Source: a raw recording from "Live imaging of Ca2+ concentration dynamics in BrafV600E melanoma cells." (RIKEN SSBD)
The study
The authors ask what triggers Ca2+ transients in mouse tumour cells, which they use as a proxy for prostaglandin E2 secretion. The collection includes intravital two-photon movies of tumours under different host conditions, wide-field recordings of cultured cells, and whole-mouse bioluminescence.

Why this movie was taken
It is one of the intravital recordings, from an untreated immunodeficient NOG host; another recording carries the same caption. A subcutaneous tumour of parental BrafV600E mouse melanoma cells expressing GCaMP6s is filmed in a skin flap of an anaesthetised mouse (930 nm). Green: GCaMP6s, brighter when cytosolic Ca2+ rises, though steady brightness can reflect expression level or autofluorescence. Blue: second-harmonic signal, mainly collagen. Channel identities are inferred; a third, unlabelled channel is not shown. Tumour age is not recorded, and no stimulus or drug is recorded. 31 frames, one per 60 s, 0 to 1803 s (about 30 min); 0.828 µm per pixel, field about 424 µm wide. Each frame is a maximum projection of 3 planes 5 µm apart, lightly smoothed, at fixed contrast. Events shorter than a minute can be missed or appear in one frame only. There is no correction for tissue motion or focus drift, so shifts, streaks or doubled edges can come from the animal.

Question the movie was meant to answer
Do melanoma cells in an immunodeficient host change their Ca2+ signal over time, and if so which cells, when and how often?

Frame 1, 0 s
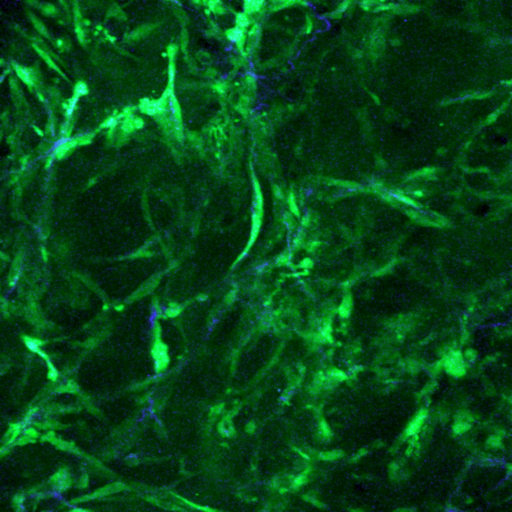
The tumour is a loose mesh of BrafV600E melanoma cells growing under the skin of a live host, threaded with sparse, thin collagen in the second-harmonic signal. Cells at rest keep cytosolic Ca2+ near 100 nM by pumping it out or into the endoplasmic reticulum. Opening store or plasma-membrane channels raises it, and GCaMP6s brightens as its calmodulin domain binds Ca2+. In many cells such a rise activates cytosolic phospholipase A2, which frees arachidonic acid for prostaglandin E2 synthesis, hence the proxy. NOG mice lack T, B and NK cells, so any transients here would have to arise without those lymphocytes, from the tumour cells themselves or from remaining stroma, myeloid cells or mechanical stress.

Most cells are dim, slender spindles, some about 90 µm long, crossing one another around dark spaces that may hold fat cells, vessels or unlabelled tissue. A minority are much brighter: a curved spindle near the centre, branched cells, and rounded bodies, some surrounded by beads that could be blebs or debris from damaged cells. One frame cannot separate high Ca2+ from high expression, autofluorescence or dying cells, so this is the baseline: only brightening and decay within the same cell will identify a transient.

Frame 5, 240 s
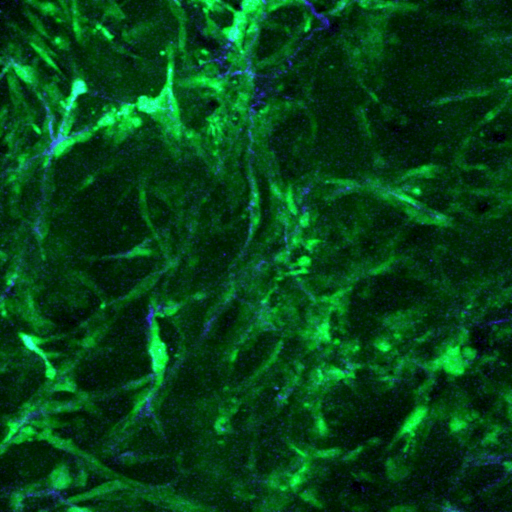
Individual melanoma cells are firing brief Ca2+ transients, each out of step with the others. The curved central spindle, bright along its length at 0 s, has dimmed by 60 s. Its upper half alone brightens at 120 s and its lower tail alone, more weakly, at 180 s; by 240 s all of it is dim. Its initial brightness was therefore a Ca2+ rise rather than just high expression. The split could mean two cells aligned end to end, or rises confined to part of one. Near one edge of the field, one fork-ended spindle lights up at 120 s and another at 180 s, and both are dim by 240 s. Several rounded cells in the dense region flare at 180 s for a single frame, and another is bright at 240 s. Neighbouring structures keep their brightness and position, so focus drift is unlikely, though movement of individual rounded cells is not excluded.

The branched cluster and large rounded bodies stay bright, which fits high expression, autofluorescence or sustained Ca2+ in damaged cells. Fast rise and recovery probably reflect store release or channel opening followed by pump clearance. No wave passes between neighbours, although one-minute sampling could miss one. Prostaglandin release is not visible here.

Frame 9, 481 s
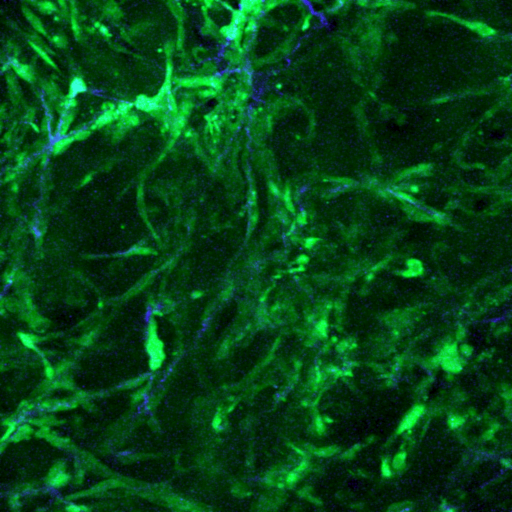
The melanoma cells keep firing asynchronously, and several now fire repeatedly at fixed sites. The curved central spindle, quiet at 240 and 300 s, brightens along its length at 361 s and is dim again by 421 s. A compact cell at the far upper edge flares at 300 s, fades, then lights up again at 481 s together with the long process beside it. The fork-ended spindle that fired at 120 s rises again, more weakly, at 361 s. Return to rest between events argues against dying cells and suggests that Ca2+ clearance and refilling of the endoplasmic reticulum still work; the trigger remains unknown.

Other cells in the dense region flare for one frame at 300 s. At 421 s little fires except a thin strand at the lower edge, lit earlier at 0 s. Several cells brighten at 481 s: a rounded cell with a dark core (probably its nucleus), two adjacent rounded bodies, and two processes near the branched cluster. The round cell has the same place and outline as one that flared at 180 s, so it probably fired twice rather than crawling into the imaged planes. One of the adjacent bodies also fired at 120 s, alone, so their pairing at 481 s could reflect local signalling or chance. The branched cluster stays bright, as before.

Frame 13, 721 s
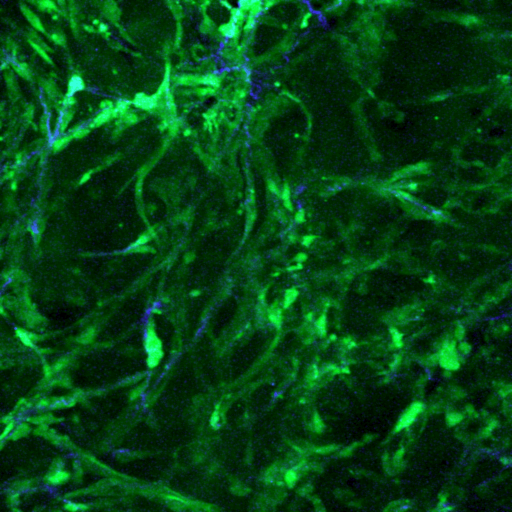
The melanoma cells keep firing out of step, with the active set changing almost every minute. The upper-edge spindle and the two adjacent rounded bodies, bright at 481 s, are dim by 541 s. A faint outline remains where the rounded bodies lay, so Ca2+ probably fell in place rather than the cells leaving. The round cell with the dark core also goes dark within that minute.

The curved central spindle fires again at 541 s, about 180 s after its last event, but only in its lower half. It is dim at 601 s. At 661 s its upper half brightens instead, together with the thin process above it, which had lit alone at 300 s. Two or more aligned cells, or separate local rises in one, could explain this.

A cell in the dense region, one beside the upper collagen strand and one at the lateral edge also flare at 541 s, a thin forked cell at 601 s, a tailed cell and several compact ones at 661 s, and two neighbours plus a separate cell at 721 s. Some are repeats: one compact cell of 661 s flared in the same place at 180 s, and one of the neighbours of 721 s at 300 s. Fixed sites that relight argue for transients in resident cells rather than cells passing through the imaged planes.

The branched cluster stays steadily bright. Without a consistent front, cell-autonomous store release or scattered local stimuli fit better than a spreading wave.

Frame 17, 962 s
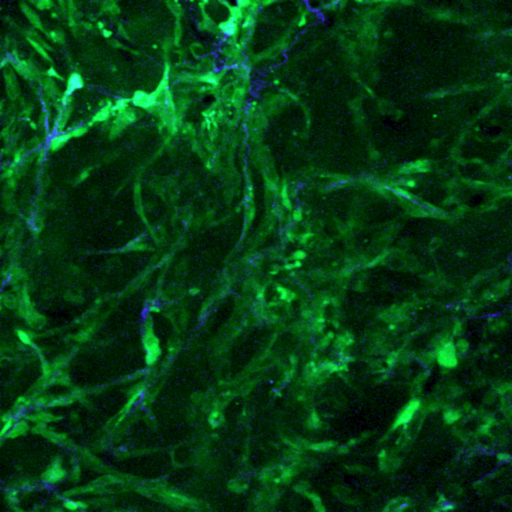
The melanoma cells go on firing out of step, and many now fire again at sites already seen to be active. The two neighbours and the separate cell active at 721 s are dim by 781 s, when a cell curved around a rounded dark space brightens along its arm; the arm is dim again at 841 s. The curved central spindle, which last fired in its lower half at 541 s, lights along roughly 80 µm at 841 s and is dim by 902 s. That extent suggests Ca2+ rose through the whole cytosol, probably by store release with or without entry. A cell near each lateral edge fires in the same frame: a fork-ended spindle that also fired at 120 and 361 s, and a club-shaped cell that fired at 541 s. They lie about 200 µm from the central spindle with quiet tissue between, so chance coincidence is likelier than spread.

One faint round cell brightens in place at 841 s, stays up at 902 s and fades by 962 s, so transient lengths vary. At 902 s a lone spindle flares lower in the tissue. At 962 s a cell brightens within about 6 µm of one active at 300 and 721 s, perhaps a further repeat after refilling its stores. The whole field, steady bodies included, dims by about 15% between 781 and 902 s, probably from a change in focus, so that fall is not a Ca2+ response. No spread between neighbours is visible.

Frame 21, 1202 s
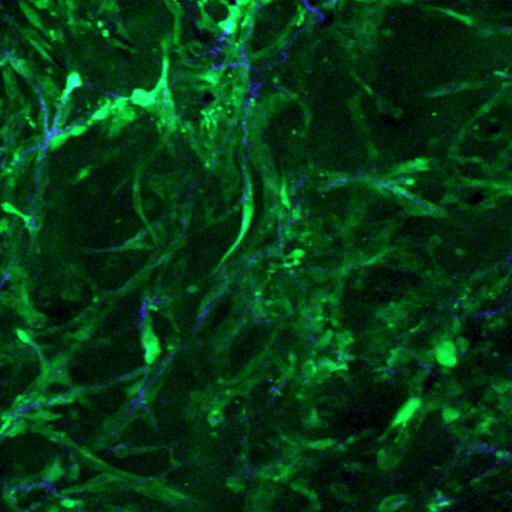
The curved central spindle fires repeatedly. It brightens along about 80 µm at 1022 s, is dim at 1082 and 1142 s, and at 1202 s lights up again, mainly in its lower half. Its last three peaks are about 180 s apart, the same spacing as between 361 and 541 s, with a longer gap of 300 s in between. Such spacing could reflect store refilling and recovery of release channels between spikes. Minute sampling makes this uncertain: a faster train of brief spikes would look like a 180 s rhythm if caught only every third frame.

Other cells fire on schedules of their own. The cell bright in the dense region at 962 s is dim by 1022 s, when one of the two rounded bodies paired at 481 s flares without its partner; the partner follows alone at 1142 s. At 1082 s the compact upper-edge cell of 300 and 481 s lights again, as does the thin lower-edge strand of 0 and 421 s. At 1142 s several separated cells fire, including the one beside the upper collagen strand, last lit at 541 s, and an elongated one in the dense region. Most are dim by 1202 s, as the club-shaped cell at the lateral edge and a process beside the compact upper-edge cell light up. The club-shaped cell has now fired in the same frame as the central spindle three times (541, 841 and 1202 s), but the central spindle also fired without it at 1022 s, so chance remains a fair explanation. Repetition at fixed sites while close neighbours stay quiet favours differences in cell excitability or very local stimuli over a shared tissue-wide trigger.

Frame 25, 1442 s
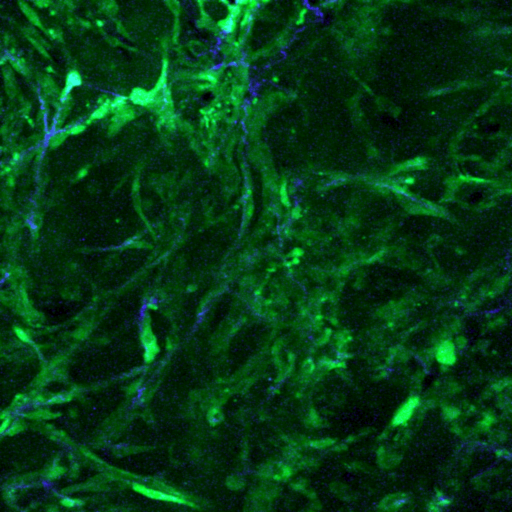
The curved central spindle remains one of the clearest repeat firers in the tumour. It is dim at 1262 and 1322 s, bright along most of its length at 1382 s and dim again by 1442 s. Its last four peaks fall about 180 s apart. That strengthens the case for an oscillation, probably cycles of store release, pump clearance and refilling, although repeated local stimulation could look the same and one-minute sampling could hide extra spikes.

Other cells repeat at their own intervals. At 1262 s the compact upper-edge cell fires again, 180 s after its flare at 1082 s and one minute after the process beside it. That process was lit at 1202 s while the compact body was dark, so the two are probably separate neighbours, which did light together at 481 s. A small tailed cell (last lit at 661 s), a rounded cell near the beads (last lit at 60 s) and a thin process above the central spindle (lit at 300 and 661 s) follow at 1322 s. At 1382 s the dense-region cell of 300 and 721 s flares once more, with a separate cell elsewhere. All are dim by 1442 s, when a roughly 50 µm lower-edge spindle flares strongly and a thin process near the lateral edge brightens modestly. These cells do not follow the central spindle's timing, so its rhythm is not shared across the tissue.

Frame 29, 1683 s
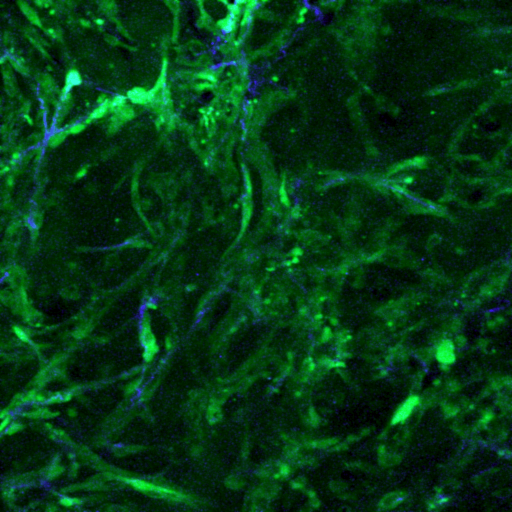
The curved central spindle fires again, but late and weakly, which argues against a strict 180 s oscillation. It stays dim from 1442 to 1623 s, with no peak at 1563 s where that spacing predicted one, and lights up along its length only at 1683 s, 300 s after the last event and about half as strongly. It had paused for 300 s once before, between 541 and 841 s. Either a spike fell between frames, or refilling and channel recovery set only a minimum wait and each release then starts by chance, as proposed for IP3-driven spikes in other cells (PMC12373179).

Other cells repeat on their own schedules. At the lower edge, the broad spindle of 1442 s is dim at 1502 s, when the thin strand beside it fires, as it did at 0, 421 and 1082 s; by 1683 s a broad cell overlapping the first spindle is bright, so at least two neighbours alternate here. At the lateral edge, the fork-ended spindle of 120, 361 and 841 s lights at 1563 s beside a rounded dark space; the process lit at 1442 s lay next to it and is probably another cell.

Several single-frame flares are also repeats: a rounded cell last bright at 240 s and the compact upper-edge cell at 1502 s, then at 1623 s the curved cell in the dense region, about 55 µm long, that fired at 781 s. Their neighbours do not follow, so there is still no sign of a spreading wave.

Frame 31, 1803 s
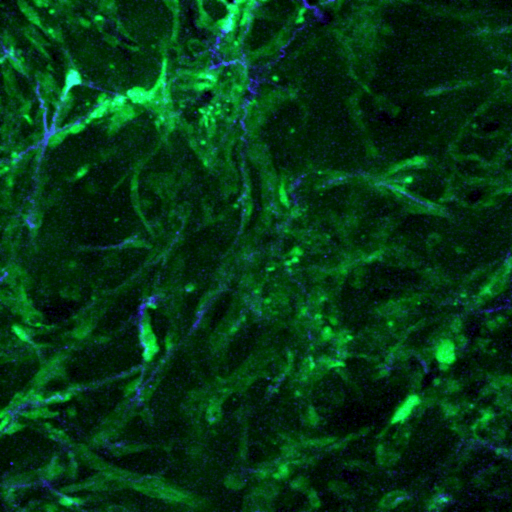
A few melanoma cells are still firing as the recording ends, with no sign of the tumour becoming synchronised. The central spindle and the lower-edge spindle, both bright at 1683 s, are dim by 1743 s and stay so at 1803 s, so each cleared its Ca2+ within about a minute, probably through pumps into the endoplasmic reticulum and out of the cell. The compact upper-edge cell flares once more at 1743 s, 240 s after its event at 1502 s and in the same outline as its flares since 300 s. At 1803 s an elongated cell at the lateral edge, also lit at 1563 s, brightens again, but it lies 200 µm or more from the compact cell, so direct spread between them is unlikely.

The branched cluster and large bright bodies hold steady, which still fits high expression, autofluorescence or sustained Ca2+.

Over 30 minutes, a minority of cells fired visibly, and most of the conspicuous ones did so more than once at a fixed site. The central spindle's main events came 180 or 300 s apart and the compact cell's strong flares never less than 180 s apart, most consistent with cell-specific store release followed by recovery. Faint flares became fewer in the last ten minutes, but the field had also dimmed by about 30%, so a real decline is unproven. T, B and NK cells are evidently not required, but their effect on firing rate, the trigger and prostaglandin output cannot be judged here.

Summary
BrafV600E melanoma cells normally keep cytosolic Ca2+ low by pumping it into the endoplasmic reticulum and out of the cell. Transients occur when channels release it faster than the pumps clear it. Here, scattered cells did this throughout 30 minutes, mostly one at a time, and many fired again at the same site. The central spindle fired at 0, 361, 541, 841, 1022, 1202, 1382 and 1683 s, with partial rises in its upper half at 120 and 661 s and its lower tail at 180 s, so it may be two aligned cells. A compact upper-edge cell flared strongly at 300, 481, 1082, 1262, 1502 and 1743 s. A fork-ended spindle fired at 120, 361, 841 and 1563 s, a club-shaped cell at 541, 841 and 1202 s, and a thin lower-edge strand at 0, 421, 1082 and 1502 s. Most rises filled a single frame, while the branched cluster and some large bodies stayed bright. No wave or tissue-wide synchrony appeared. Store release with pump clearance and refilling is the likeliest mechanism, but Ca2+ entry and local stimuli remain possible. Prostaglandin E2 is not shown; in MDCK epithelial cells only about one Ca2+ transient in ten evoked a prostaglandin-driven response in neighbours (PMC10945702).

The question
Partly. Some melanoma cells in this NOG host clearly change their Ca2+ signal. Spindles, tailed cells and rounded cells all take part. Of 25 conspicuous sites followed after allowing for tissue drift, about 20 lit at least twice and eight at least three times. The central spindle's main events came about 180 or 300 s apart; other repeats were spaced from 180 s to about 21 min. These are lower limits: in another untreated tumour of this collection, filmed every 6 s, transients lasted a median of about 42 s at half height (19 measured), so one-minute frames must miss many. Faint flares became fewer after about 1200 s while strong ones did not clearly decline; the whole field dimmed by about 30%, with its steepest fall at 781–902 s, so a falling rate is unproven. T, B and NK cells are not required, but without a matched immunocompetent comparison their influence cannot be judged.

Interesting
1. The central spindle's gaps, counting the weak lower-tail rise at 180 s, were 180 s three times, then 300 s, 180 s three times and 300 s again. The strong flares of the compact cell were also never closer than 180 s. This suggests a recovery time followed by release with some chance in it. Confidence is low, because a faster train sampled once a minute could give the same spacing. Imaging every 1–2 s, then blocking store refilling or Ca2+ entry, would test this.

2. Cells in the crowded mesh fire while their neighbours stay quiet, and two touching rounded bodies fired together at 481 s but separately at 1022 and 1142 s. This suggests weak coupling or unequal excitability. Confidence is moderate for the isolation, low for the cause. Uncaging IP3 in single cells, with gap-junction or purinergic blockers, would separate these possibilities.

3. The two-lobed cell near one lateral edge loses much of its bright area, mostly between 721 and 902 s, when the whole field also dims, so a shift in focus is the likeliest cause. The large rounded body in the dense region keeps its core brightness but looks more compact, which could be rounding, recovery from injury or the same focus change. Confidence is low. A Ca2+-insensitive reference protein, a death dye and deeper stacks would help distinguish them.

